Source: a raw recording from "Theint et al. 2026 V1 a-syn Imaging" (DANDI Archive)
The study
The authors inject primary visual cortex (V1) of Thy1-jRGECO1a mice with alpha-synuclein pre-formed fibrils, which seed aggregates like those of Lewy body dementias, or with a control solution, and image the awake mice through a cranial window over the following months.

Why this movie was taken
It is one of many recordings of spontaneous and visually evoked activity, collected to compare fibril and control mice over time. Here the mouse is head-fixed before a black screen, 5 months after injection; which injection it got is not stated. Two-photon imaging of upper-layer V1 shows jRGECO1a, a red calcium indicator that brightens when neurons and their processes fire; it does not report aggregates. Left: fluorescence. Right: dF/F, the rise above each pixel's 30th percentile in this clip, black 0% to white +93%; faint flickering grain is photon noise. The clip is a 59.6 s excerpt (150 frames, 0.4 s apart, each averaging 4 raw frames taken at 10 Hz), so fast events are blurred. Pixels are 1.1 µm; each panel is about 410 µm wide. Frames are rigidly aligned; motion in depth remains, and bleaching is not corrected.

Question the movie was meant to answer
Which neurons are spontaneously active without visual stimulation, how often, and are they active together or separately?

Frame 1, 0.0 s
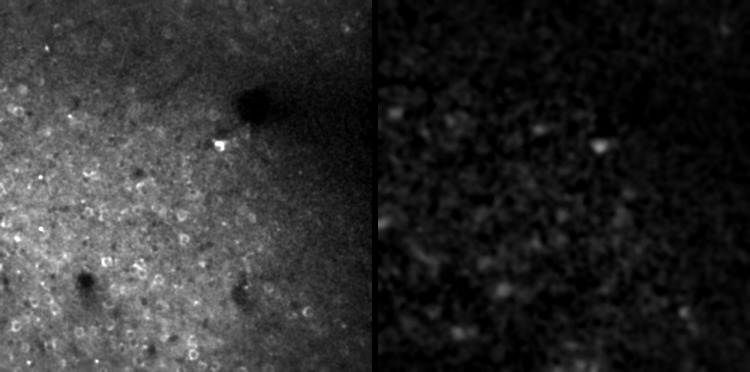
The upper layers of V1 hold a dense network of neurons, and under Thy1 jRGECO1a should mark mainly excitatory pyramidal cells. Many somata appear as rings about 10 µm across because the indicator fills the cytoplasm and is largely kept out of the nucleus. The diffuse glow between them is neuropil, the mesh of dendrites and axons, and the round dark gaps are probably blood vessels, which carry no indicator. When a neuron spikes, calcium enters through voltage-gated channels, jRGECO1a brightens within tens of milliseconds, and the signal decays over several hundred, so a 0.4 s frame reports bursts better than single spikes.

With no stimulus, firing should reflect recurrent cortical input and the animal's arousal. The recording asks whether this activity is sparse or shared, which fibril-seeded pathology might alter.

At this moment the network is mostly quiet. A few scattered soma-sized spots sit modestly above baseline, while the neuropil shows no broad rise, arguing against a population-wide event. The strongest is a compact bright body beside the largest dark gap, perhaps an active neuron, though a steadily bright object shifting in depth could look similar. A faint elongated streak may be an active dendrite. Resting brightness alone does not show firing: the small, intense puncta may be indicator accumulated in lysosomes, as known for jRGECO1a.

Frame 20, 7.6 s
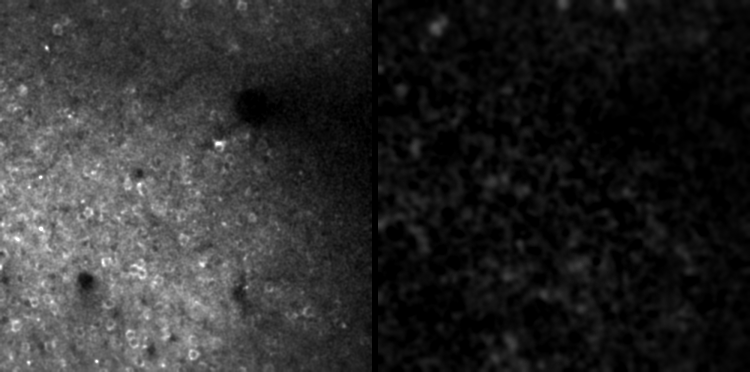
Individual V1 neurons fire in brief, staggered bursts, and once many of them rise together. Two somata brighten at 1.2 s: one has a faint strand below it that may be its dendrite, and the other is triangular like a pyramidal cell. A different cell leads at 2.4 s. At 4.4 s about a dozen somata are active at once, led by a soma far from the large vessel, and the neuropil rises by 7–9%. Because neuropil pools calcium from many dendrites and axons (PMC5519560), this suggests a brief shared drive. The triangular cell fires again at 4.8 s and is fading by 5.2 s, so at least some cells repeat within seconds.

At 6.4 s another soma flares strongly and is near baseline at both neighbouring samples, consistent with a short spike burst whose calcium is quickly cleared.

By 7.6 s most of the field is quiet while the ring outlines hold their places, so this lull is probably real. The bright body beside the large vessel waxes and wanes on its own schedule, which suits small focus changes better than spiking.

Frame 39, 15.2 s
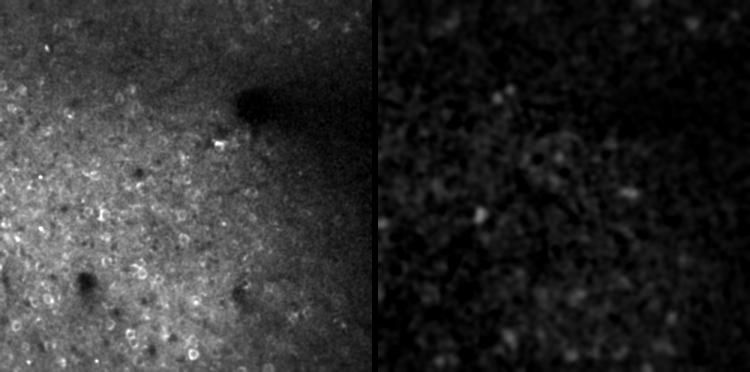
Spontaneous firing continues in changing groups, and some neurons are active repeatedly. The triangular soma that fired at 1.2 and 4.8 s flares at 8.8 s, is dim by 10.0 s and gives a weaker burst at 10.8 s, still fading at 11.2 s.

Firing gathers between 12.0 and 12.8 s, when nearly ten somata are active in each sample. A soma about 135 µm from the large vessel and another midway between that vessel and the lower ones peak together at 12.0 s. As both fall at 12.4 s, a neuron about 30 µm from the lower vessel farther from the dark area peaks, along with one on the side of the field below the largest vessel, which returns weakly at 15.2 s. Loosely shared recurrent drive or arousal could recruit them, but their staggered peaks and the small neuropil rise argue against one synchronous volley. Few cells are active at 14.0 s.

The soma that flared at 6.4 s fires again, peaking at 14.8 s and already fading at 15.2 s; its elongated outline may include the base of a dendrite. Bright spots at the field's edge may come from alignment, so I would not count them as firing.

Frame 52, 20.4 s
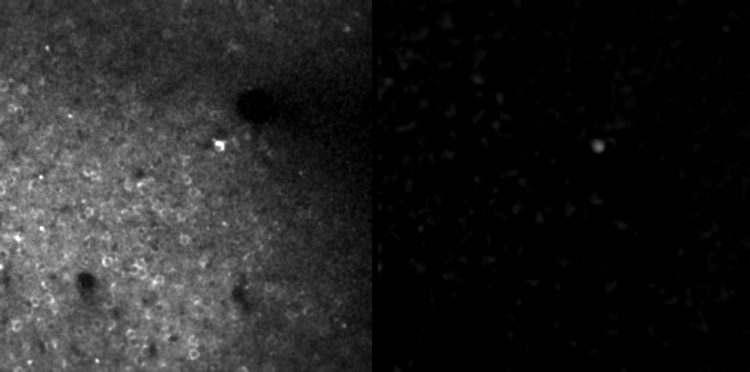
Single neurons keep bursting one after another, and neighbours do not fire in lockstep. The elongated cell that led at 15.2 s is silent by 16.0 s and flares again at 16.8 s. A soma roughly 25 µm away does nearly the opposite: it fires strongly at 15.6 s, is already fading at 16.0 s, is near baseline at 16.8 s and gives an equally strong transient at 18.8 s. Another soma, about 60 µm from the bright body beside the large vessel, rises at 16.8 s, dips at 17.2 s, peaks at 17.6–18.0 s and is gone by 18.8 s, probably two short spike trains. At 19.6 s several somata on the side away from the large vessel rise moderately together with a small neuropil increase, suggesting a loosely shared drive.

By 20.4 s firing has nearly lapsed and the neuropil has dropped below its usual level. Most ring outlines remain where they were, so much of this lull is probably real, although the bright body changes shape slightly and a small focus shift may add to it.

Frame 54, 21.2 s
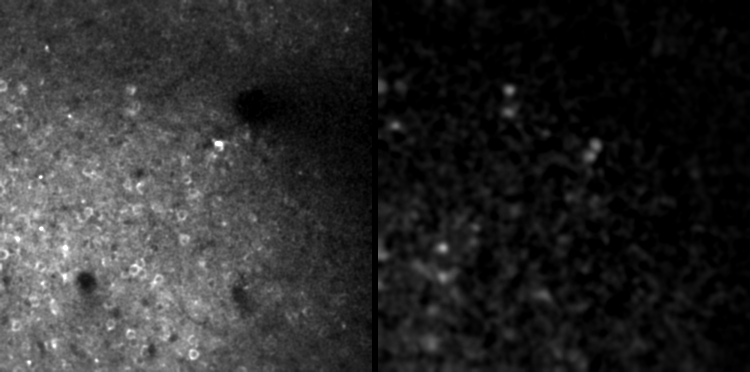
V1 leaves its lull with one strong, brief burst and then a wider set of active cells. At 20.8 s a soma midway between the large vessel and the lower ones, probably the one that peaked at 12.0 s, flares; by 21.2 s it is back near baseline with its ring still in place. So fast a fall is expected of a short burst, since in the V1 of similar mice the signal halves in 0.11–0.18 s (PMC6181368). A short streak about 40 µm away brightens with it, perhaps its dendrite or a second, co-active cell.

At 21.2 s about a dozen somata rise. The strongest are two about 30 µm apart beside the lower vessel farther from the dark area, and a weaker pair about 23 µm apart lies on the side of the large vessel away from the dark area. The neuropil climbs with them, most in the lower field, where it reaches about 7% above baseline. Weakly shared synaptic drive fits this, although a small refocusing after 20.4 s may contribute. A faint spot about 16 µm from the bright body also rises, perhaps a dim neuron beside it.

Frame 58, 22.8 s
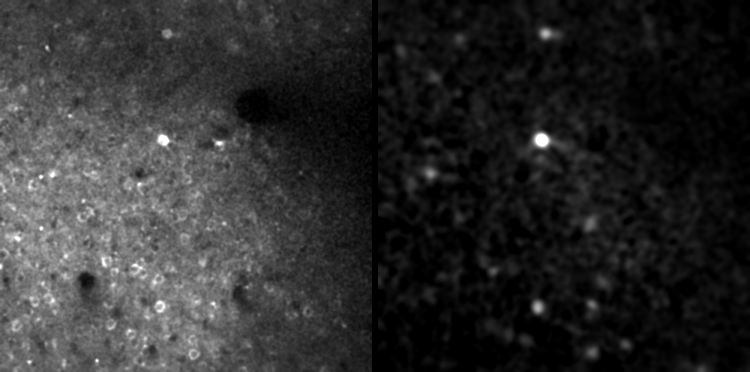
One V1 neuron is firing for longer than the brief bursts seen so far, and others join it for shorter times. The soma roughly 60 µm from the bright body beside the large vessel, which burst at 17.6 s, rises abruptly at 22.0 s, stays high and is brightest at 22.8 s. New spikes are probably adding calcium faster than the cell clears it. It looks filled rather than ringed, and the neighbouring body beside the vessel shrinks meanwhile, so a focus shift may exaggerate the rise.

At 22.4 s three more somata peak. Of two lower cells about 55 µm apart, one is gone by 22.8 s while the other, still a clear ring, is only fading. The third, about 120 µm from the leading cell on the side away from the lower vessels, stays active with a short streak beside it, perhaps a dendrite. The pair near the lower vessel had faded by 22.0 s. This overlap could reflect shared input or chance; different durations and only a small neuropil rise argue against a population event.

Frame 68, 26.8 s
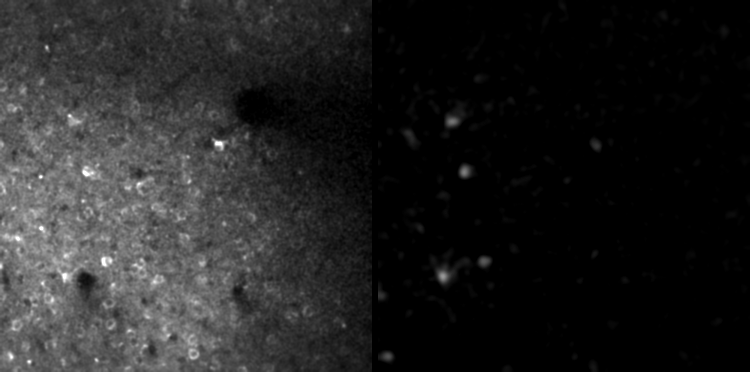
The sustained burst in the leading V1 neuron ends, and firing passes to changing small groups. That cell is still strong at 23.6 s, weak at 24.0 s and gone by 24.8 s. A fall within about a second after nearly 2 s of strong signal fits spiking that stops and calcium that is then cleared. Another soma about 120 µm away, the one that burst at 15.6 and 18.8 s, flares again at 23.6 s. As it declines at 24.0 s, a neighbour about 30 µm away rises, then brightens again at 25.2–25.6 s with a dimmer moment between, probably repeated bursts.

At 25.6 s several close pairs are active together, but diverge: one pair has mostly faded by 26.0 s, while in another only one cell strengthens. Shared local input could start such overlap, with each cell's own drive setting its duration. A different soma leads at 26.4 s.

By 26.8 s a soma beside a lower vessel brightens with short radiating strands, probably proximal dendrites. The neuropil has fallen to a low level while the ring outlines hold, so the network is probably becoming quieter.

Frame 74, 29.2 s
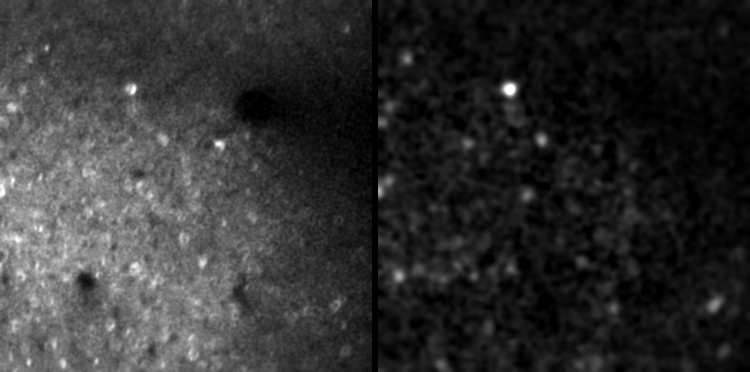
Firing nearly lapses and then resumes in different V1 neurons. The cell with radiating strands fades by 27.2 s and is near baseline at 27.6 s, when no soma stands out. Ring outlines remain clear, so this lull is real.

At 28.4 s a soma about 18 µm from the bright body beside the large vessel flares and has mostly faded by 28.8 s, a short spike burst. The bright body swells at the same moment and many outlines change, so the focal plane has probably moved slightly. A cell above the lower vessel on that side stays active through 28.8 s, so the two overlap but differ in duration.

At 29.2 s a soma about 135 µm from the large vessel, probably the one that peaked at 12.0 s, jumps from baseline to one of the strongest signals so far, with a faint strand below, perhaps a dendrite. About a dozen somata are active and the neuropil rises by about 8%, as at 4.4 s. Shared synaptic input fits this, although blurred rings show that the tissue also moved during this sample and may have exaggerated some rises.

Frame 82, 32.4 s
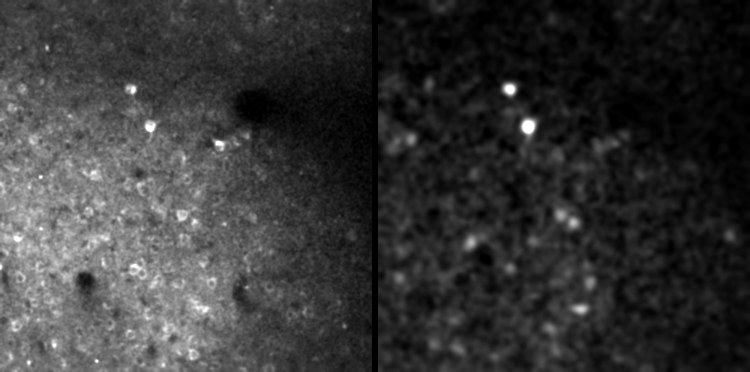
V1 becomes steadily busier, and neighbouring neurons burst together but stop on their own schedules. The soma that jumped at 29.2 s stays bright through 30.4 s, weakens by 30.8 s and is only faint at 31.2 s. Its signal far outlasts the indicator's decay, so spikes probably continued at a falling rate. It fires again from 32.0 s.

Two somata about 24 µm apart, beyond the lower vessel on the side away from the dark area, are both bright at 30.8 s. One has faded by 32.0 s, whereas the other stays strong until then and falls sharply at 32.4 s. Two other cells active at 30.4 s are quiet by 30.8 s.

At 32.4 s activity is the most widely shared so far. A soma about 44 µm from the refiring cell leaps from baseline, a close pair elsewhere rises, and in all about 18 somata are active while the neuropil rises by 9–15%, most in the lower field. Ring outlines stay resolved, so a brief synaptic drive reaching many cells is more likely than tissue motion.

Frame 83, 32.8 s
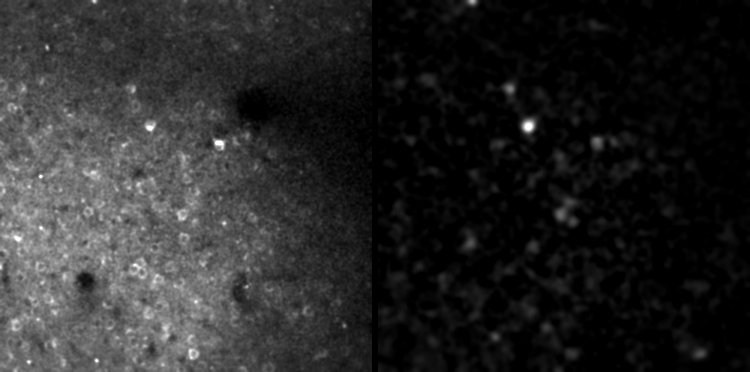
The shared moment at 32.4 s ends within one 0.4 s sample, and two V1 neurons about 44 µm apart part ways. The refiring soma, bright at 32.4 s, is now only slightly above baseline, though its ring is still faintly visible. Its second burst was therefore probably much shorter than the first one. The neighbour that leapt up at 32.4 s remains the strongest cell, suggesting that it kept spiking or took on a larger calcium load. Any shared input could have started both, but each cell's own drive seems to set when it stops.

The close pair weakens, and an elongated soma-sized body beside the lower vessel on the dark-area side falls to near baseline. The neuropil drops across the field too, from about 12% above baseline to about 1%. Ring outlines and the bright body beside the large vessel change little, so the common input has probably stopped and its calcium been cleared, as this fast indicator allows within 0.4 s.

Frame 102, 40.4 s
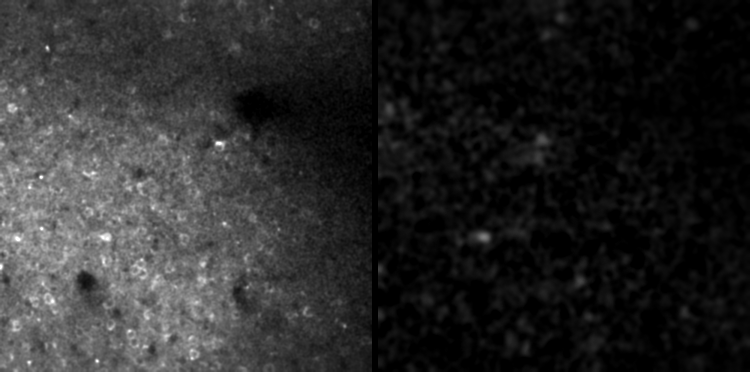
V1 passes through its busiest few seconds so far, and then firing thins to a few weakly active neurons. The neighbour that led at 32.8 s has faded by 33.6 s, while the cell that had just quieted fires again from 33.2 s and stays strong until 34.8 s, so the two shared a start at 32.4 s but then fired apart.

From 33.6 to 34.4 s a soma about 45 µm from the lower vessel farther from the dark area gives one of the clip's strongest transients, with branching strands that are probably its proximal dendrites. It is halved by 34.8 s and near baseline by 35.6 s, leaving a resting ring. A cell about 40 µm away stays moderately active meanwhile and is strongest at 35.2 s. Above the other lower vessel a soma flares at 34.8 s, when the neuropil is modestly raised. Loosely shared input could recruit them, but their peaks are staggered.

From 35.6 s fewer cells are active, and few stand out at 38.0 s. Many rings persist, suggesting a real decline, though the bright body changed shape around 36 s. The soma of the 15.6, 18.8 and 23.6 s bursts gives two small separate ones at 39.2 and 40.4 s.

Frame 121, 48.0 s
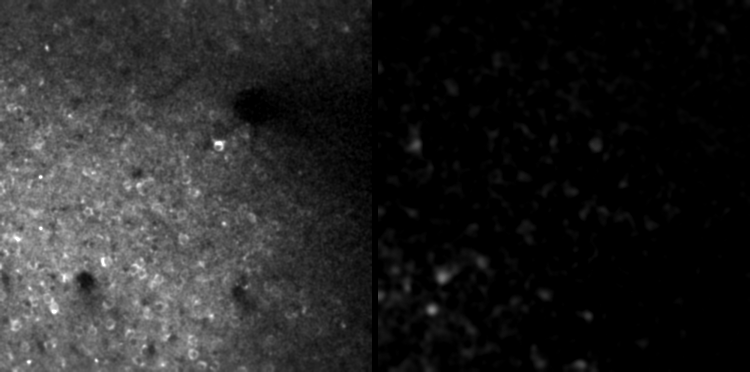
V1 alternates between near-silence and short-lived groups. The soma active at 39.2 and 40.4 s is quiet by 41.6 s, when only one cell low in the field stands out, and at 42.0 s none does. A few scattered somata are active at 42.8 s. At 43.6 s two other somata lead, one of them the elongated cell of 6.4 and 14.8 s, which is still bright at 44.0 s.

At 44.4 s firing stops almost completely and the neuropil falls to about 8% below baseline, while rings stay sharp; this is a genuine network lull. It ends at 46.0 s, when a group rises near the lower vessel farther from the dark area and the neuropil climbs with it, again most in the lower field.

One soma about 45 µm from that vessel stays active from 46.0 s and is brightest at 47.6 s, through repeated or continued spiking. It touches the branching cell of 34.0 s, whose resting ring is visible beside it. Another, about 38 µm away, strengthens at 48.0 s. Shared local input could recruit them, with each cell timing its own burst.

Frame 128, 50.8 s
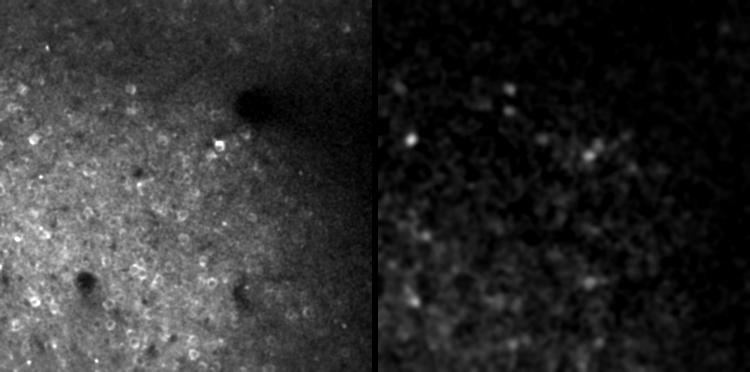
V1 passes through another lull, then several neurons fire as the neuropil rises more broadly. Of the pair near the lower vessel farther from the dark area, the soma 45 µm from that vessel has faded by 48.4 s. Its partner lasts one sample longer, so again they stop separately. A cell about 40 µm from the other lower vessel flares at 48.4 s and is weak by 48.8 s, when a more distant soma on that vessel's dark side rises.

At 49.6 s only one soma stands out. Many rings persist, supporting a real lull. At 50.0 s three others begin; one, about 60 µm from the bright body and perhaps the sustained cell of 22.0 s, peaks at 50.4 s and is nearly gone by 50.8 s.

By 50.8 s a new set is active, including a strong soma far from the large vessel and a pair 24 µm apart. The lower half brightens diffusely while rings stay clear, so shared synaptic input is plausible. The bright body has also changed, so depth motion may add to it.

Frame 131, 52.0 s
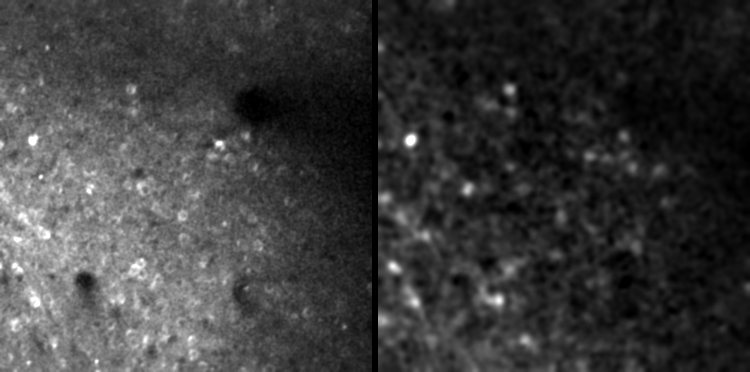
V1 moves through a brief lull and a small burst into the broadest activity so far. By 51.2 s nearly all the 50.8 s cells are near baseline while most rings stay clear, so firing probably did pause. At 51.6 s several somata toward the dark area flare, three of them spaced roughly 55 and 90 µm apart, with clear rings. All three have dropped sharply by 52.0 s.

At 52.0 s about twenty somata are active at once and the neuropil rises by 14–19%, most in the lower field. The strong cell far from the large vessel returns brighter and looks filled, suggesting a second, larger burst. One of the 24 µm pair returns too, and elongated cells on the far side light up along long thin strands, probably dendrites or axons carrying calcium. Shared synaptic drive to many neurons is the best explanation, since somata, processes and neuropil all rise together. Some rings blur, so the tissue probably also moved during this sample, perhaps as the animal did, and some strands may owe part of their visibility to that.

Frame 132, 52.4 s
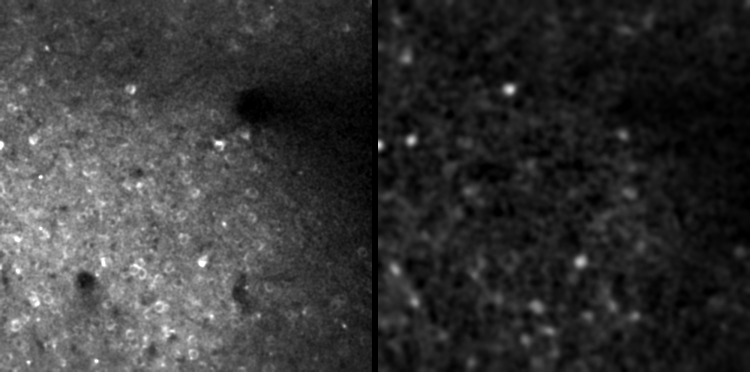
The shared activity of 52.0 s is ebbing but not over: the neuropil is still 10–12% above baseline, and about fifteen V1 neurons remain active. Most of the long strands have faded, though one still links two bright bodies on the far side of the field, as expected if calcium is clearing from active processes. Many rings look sharper than before, so less tissue movement may also contribute to the change.

Individual cells go their own ways. The strong soma far from the large vessel is dimmer but clearly above baseline, as expected if its burst is ending and calcium is being cleared. The soma about 135 µm from the large vessel strengthens instead, probably the cell that fired repeatedly from 29.2 s. A soma about 50 µm from the lower vessel nearer the dark area, which flared at 34.8 s, jumps from baseline, and another, about 70 µm from it, rises modestly with a clear ring. The soma with the short process near the other lower vessel falls sharply, so its burst has probably ended.

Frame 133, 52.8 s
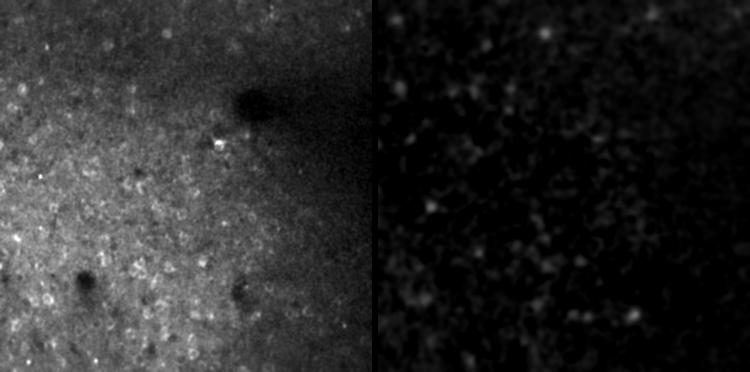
V1 quiets abruptly here, probably because spiking pauses across much of the network. The neuropil falls from about 11% above baseline to baseline itself. The soma about 135 µm from the large vessel and the strong soma farther out lose most of their signal and nearly disappear from the fluorescence. Both are almost invisible when quiet, as at 50.0 s, so this is how they look at rest. A faint signal remains in each, consistent with calcium still being cleared: in the V1 of similar mice this indicator halves in 0.11–0.18 s (PMC6181368), so a pause of one sample is enough. Most other rings and the bright body beside the large vessel keep their outlines, which argues against a change of depth.

The soma about 50 µm from the lower vessel nearer the dark area drops to a faint remnant. A cell about 30 µm beyond that vessel stays active and is slightly brighter, so not every neuron joins the pause. A soma far from the lower vessels rises modestly; it also fired at 13.2 and 22.4 s, so this is probably a real burst.

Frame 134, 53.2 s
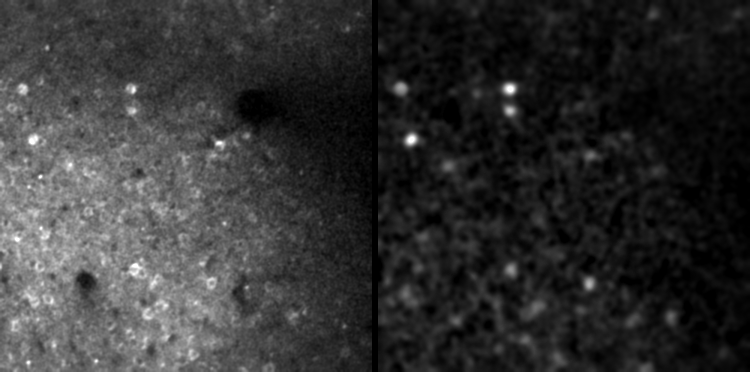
V1 fires together again after a pause of a single sample. The soma about 135 µm from the large vessel is bright again with a neighbour 24 µm away, and a cell much farther out, the strong one of 52.0 s, is the brightest. Both previously named cells kept a faint signal at 52.8 s and now return to full strength, so each probably stopped and started a new burst within 0.8 s. A fourth soma, about 60 µm from the brightest, was already a visible ring and rises further.

A clear ring about 35 µm from the lower vessel nearer the dark area rises from baseline, while the active cell beyond that vessel fades. The neuropil recovers with them, to 7–11% above baseline. A fall and return of neuropil and several distant somata on the same schedule point to a shared drive arriving in waves, perhaps linked to arousal or movement, although the clip has no behavioural record to test this.

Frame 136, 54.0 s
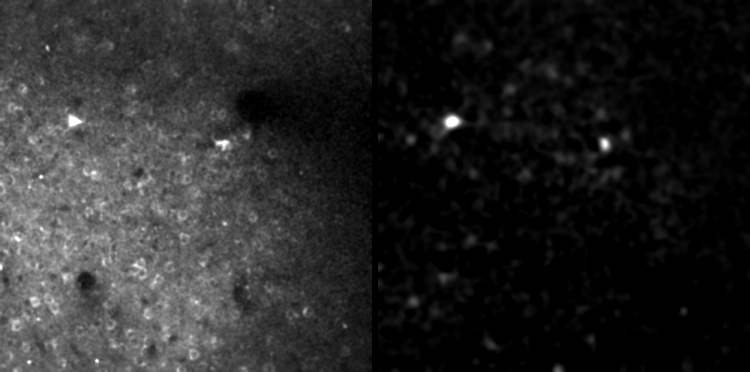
One V1 neuron gives one of the strongest transients so far as the rest of the visible activity falls away. This soma, about 70 µm from the repeatedly firing cell that lies 135 µm from the large vessel, rises at 53.6 s and is intensely bright at 54.0 s. Its filled, triangular outline resembles a pyramidal cell body with a proximal dendrite, and it matches the triangular cell that burst at 1.2, 4.8, 8.8 and 40.0 s. The two-step rise suggests continued spiking. Little of the cell shows between its bursts, so the absence of a ring beforehand does not point to movement.

The 24 µm pair stops separately: the neighbour fades by 53.6 s, while the repeatedly firing cell lasts until then and is only a faint ring at 54.0 s. That remaining ring makes a real end to its burst plausible. At 53.6 s a soma about 45 µm from the bright body and two lower cells also rise, then fade. As the neuropil falls to baseline the bright body changes shape markedly, so a depth shift probably adds to the quieting near it.

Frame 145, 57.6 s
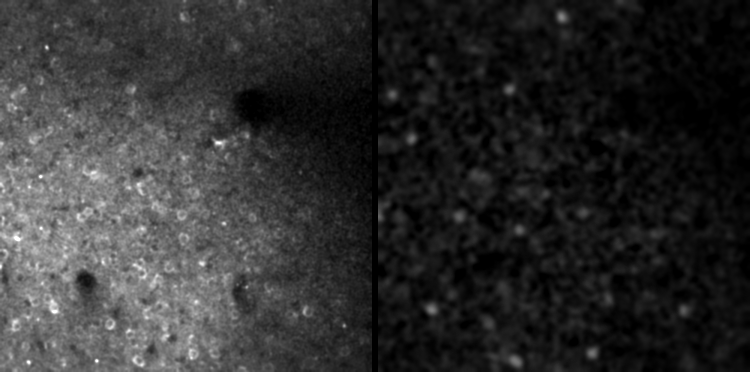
V1 hands firing from one small set of neurons to another, with a near-silent gap between. The triangular soma weakens but stays active at 54.4 s, as three others rise: one about 65 µm from the bright body, probably the sustained cell of 22.0 s, one far from the lower vessels, and the cell 45 µm from the lower vessel farther from the dark area. At 55.2–55.6 s no soma stands out and the neuropil sinks to about 10% below baseline, the quietest moment so far. Many rings persist, so this is a real lull, as if a common drive had been withdrawn.

A soma about 50 µm from the other lower vessel, probably the cell that jumped at 52.4 s, then fires from 56.0 s and is only fading at 56.8 s, suggesting several spikes. By then a close pair low in the field and a clear ring toward the dark area have joined it.

At 57.6 s most of these cells are quiet, although one of the low pair stays active, and scattered others rise weakly, including the 45 µm cell again. The neuropil has recovered to about 6% above baseline, so shared input is building without a strong somatic event.

